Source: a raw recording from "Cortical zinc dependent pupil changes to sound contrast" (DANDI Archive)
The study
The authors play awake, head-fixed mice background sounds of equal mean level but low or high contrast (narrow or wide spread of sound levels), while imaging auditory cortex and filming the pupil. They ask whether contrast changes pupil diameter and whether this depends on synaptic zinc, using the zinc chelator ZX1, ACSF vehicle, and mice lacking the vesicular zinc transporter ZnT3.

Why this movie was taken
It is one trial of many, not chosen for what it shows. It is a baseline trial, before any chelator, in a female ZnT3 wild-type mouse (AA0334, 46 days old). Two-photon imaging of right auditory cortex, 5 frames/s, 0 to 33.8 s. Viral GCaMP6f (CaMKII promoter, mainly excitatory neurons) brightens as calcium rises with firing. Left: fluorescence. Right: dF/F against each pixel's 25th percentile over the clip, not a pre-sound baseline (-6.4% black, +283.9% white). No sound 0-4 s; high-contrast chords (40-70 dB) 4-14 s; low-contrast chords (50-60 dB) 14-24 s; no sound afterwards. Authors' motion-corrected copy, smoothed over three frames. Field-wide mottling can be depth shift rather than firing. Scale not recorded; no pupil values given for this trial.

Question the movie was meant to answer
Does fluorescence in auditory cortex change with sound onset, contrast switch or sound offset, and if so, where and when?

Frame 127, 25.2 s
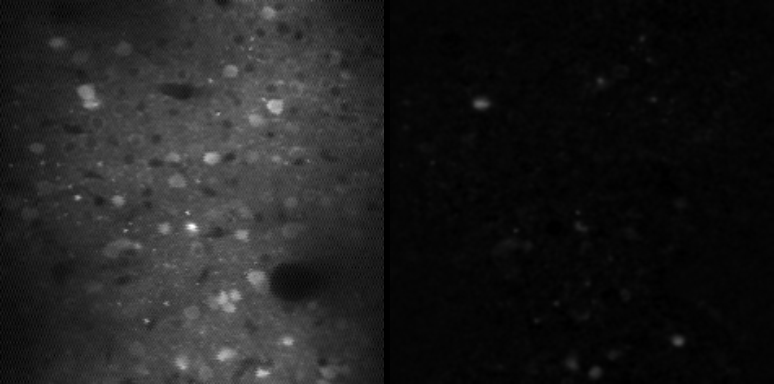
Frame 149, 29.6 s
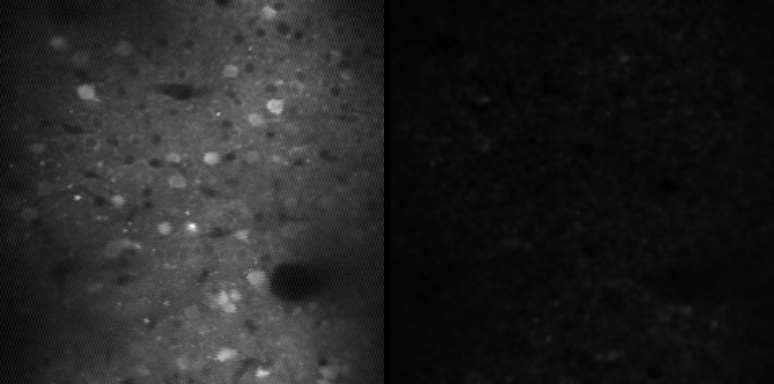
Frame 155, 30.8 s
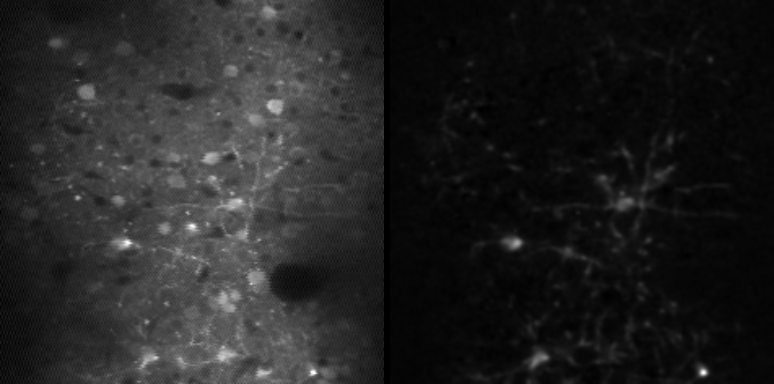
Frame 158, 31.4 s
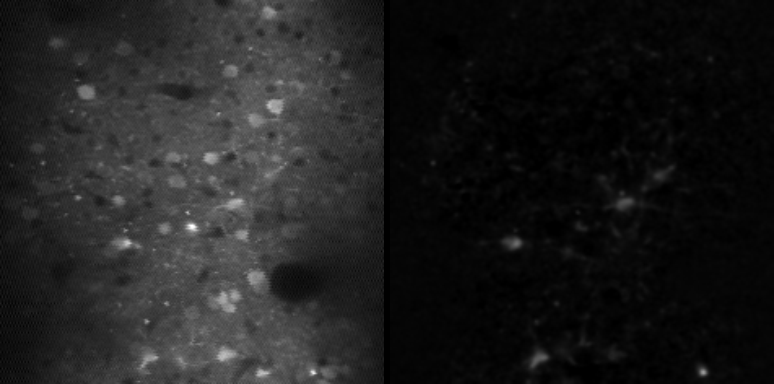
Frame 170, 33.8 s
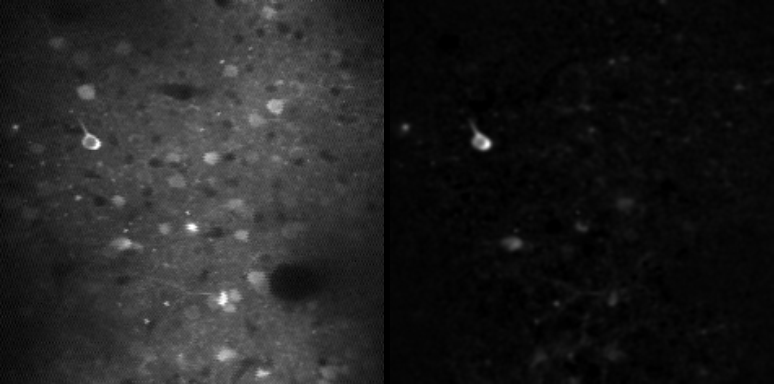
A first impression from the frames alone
In silence, a diffuse neuropil rise comes before somata and long neurites light together, starting as the neuropil begins to fall. From 29.2 s neuropil rises to about 15% above its 28.8 s level by 30.0 s while cell outlines hold. Sharp neurites and somata then appear at 30.2-30.8 s, as the diffuse signal turns down. Pale somata gain proportionally only about half as much as the neuropil, and vessels stay dark, so a uniform brightness change fits poorly. Inference: many fine axons and dendrites receive input first, then a few neurons cross threshold and fire into their dendrites. The order is unusual because the broad signal leads the sparse one by several frames, and it happens more than 6 s after sound offset.

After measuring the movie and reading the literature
One diffuse glow preceded a synchronous neuron burst
Once in this silent stretch, a faint glow spread through a patch of mouse auditory cortex, and as it began to fade a few nerve cells and their branches lit together; no other mouse's movie showed the same clear order, and whether the glow caused the burst is untested.

The causal test is missing and the available counts go against generality, so the claim is narrow: one event in one mouse. About five seconds after the sound ended, diffuse fluorescence between cells rose by 11% over one second. As it began to fall, a few neurons and their branches lit together. All 25 measurable structures lag the diffuse half-rise by 0.8-1.2 s, but they belong to a few cells firing once.

The order is not a display effect. The smoothing reaches only one frame, and undoing it keeps the lag; the raw unsmoothed frames were not available. The image did not shift sideways. The fixed cell pattern kept its strength, where a true 11% brightening would have raised it and blur lowered it. The glow is therefore added light. The finding that pale somata gain proportionally less follows from their brighter baseline and is not a separate biological result.

What emits the glow is inferred. Six small in-plane spots rise with it and none belongs to the later-lit set, so the first phase is not purely diffuse. Its fine pattern partly resembles rises at 27.4, 33.3 and 19 s, but not the later branches. Calcium in processes of other cells, partly out of focus, fits best.

That these processes carried input which pushed the late cells over threshold is untested. The 27.4 s glow was followed by no burst, that at 24.2 s coincided with one, and only the smaller event at 33.2 s had a similar lead. Without the last six seconds of the trial the lead vanishes. Across all six movies, 4 of 26 sparse onsets in steadier stretches had a 3-4 frame lead, two of them here; of the two elsewhere, one is movement and one has the neurites peaking with or before the glow. Twelve of 26 had no rise, or a simultaneous or later one; the other ten had longer, mostly loose leads. Pupil and movement are missing for this trial, so a shared arousal drive remains possible.

A comparable order is published for striatal cholinergic neurons, over many events, and was attributed to spikes of many cells rather than to synaptic input. The source paper could not be read; its record does not mention this. This is a real single example of a known kind of sequence. Many silent-period events from this mouse, aligned to pupil and movement, would decide whether the order is more than coincidence.

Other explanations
1) Chance or shared drive (arousal, movement) with different delays, about 60% as the reason for the order. For: the 27.4 s rise (5.8%) is followed by at most 39 sharp pixels; 24.2 s is simultaneous; onset at frame 72 precedes its rise; without frames 141-170 the +5-frame lead is gone (r -0.25, best lag +2, p=0.34); 20% of later frames lie within 8 frames of a >3% rise. Against: 0 of 110 circular shifts match with the late events, but that rests on one large event and one small one. 2) Out-of-focus cells or apical dendrites as a veil, perhaps 35% of the light, compatible with the main reading. For: dark cell-sized holes gain 19.6 counts against 26.5. 3) Subthreshold calcium in the same dendrites: late structures show a median 3% of peak beforehand; under 10%. 4) Depth shift: stable pattern and shift; about 5%, as one plane has no axial reference. 5) Brightness or blood absorption: gain control rejects a multiplied change; under 5%.

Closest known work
PMC6338468 (passages opened) is nearest: in striatal cholinergic interneurons imaged with a GCaMP6s microendoscope, neuropil rises begin about 2 s before somatic events, averaged over 44 pairs; slice tests assign neuropil calcium mainly to back-propagating spikes of many cells, little to synaptic input. Same: order and seconds scale. Different: region, cell type, optics, many events. Left as new: one awake auditory-cortex example with resolved neurites that were quiet beforehand. It weighs against 'input first'. PMC5519560 (passages opened): V1 neuropil is coherent over the field and cites Kerr et al. 2005 for mostly axonal spontaneous neuropil; no lead in the passages read. PMC8632658 (opened): no match for 'neuropil' or 'preced'. PMC13326863 (abstract only): whisking-related auditory-cortex activity, a possible unmeasured driver.

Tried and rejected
Could processing make it? The 1-2-1 smoothing reaches one frame either side; approximate deconvolution keeps the order, though unsmoothed data were unavailable. The left fluorescence panel was used (contrast inverted), so the percentile baseline of the dF/F panel plays no part in the measured lag. Nothing is projected or averaged over trials; a single plane cannot exclude out-of-focus light. The event was selected by the first reader from one trial, which favours striking coincidences.
Dropped: a misplaced vessel mask showing a false +14% (corrected); a failed registration script; coarse early-late similarity (r 0.30 at 20 px), which follows labelling density; automated lags in moving stretches; two apparent repeats in other6. Main-movie frame 103 has a nominal 9-frame lead, judged too loose to pair.

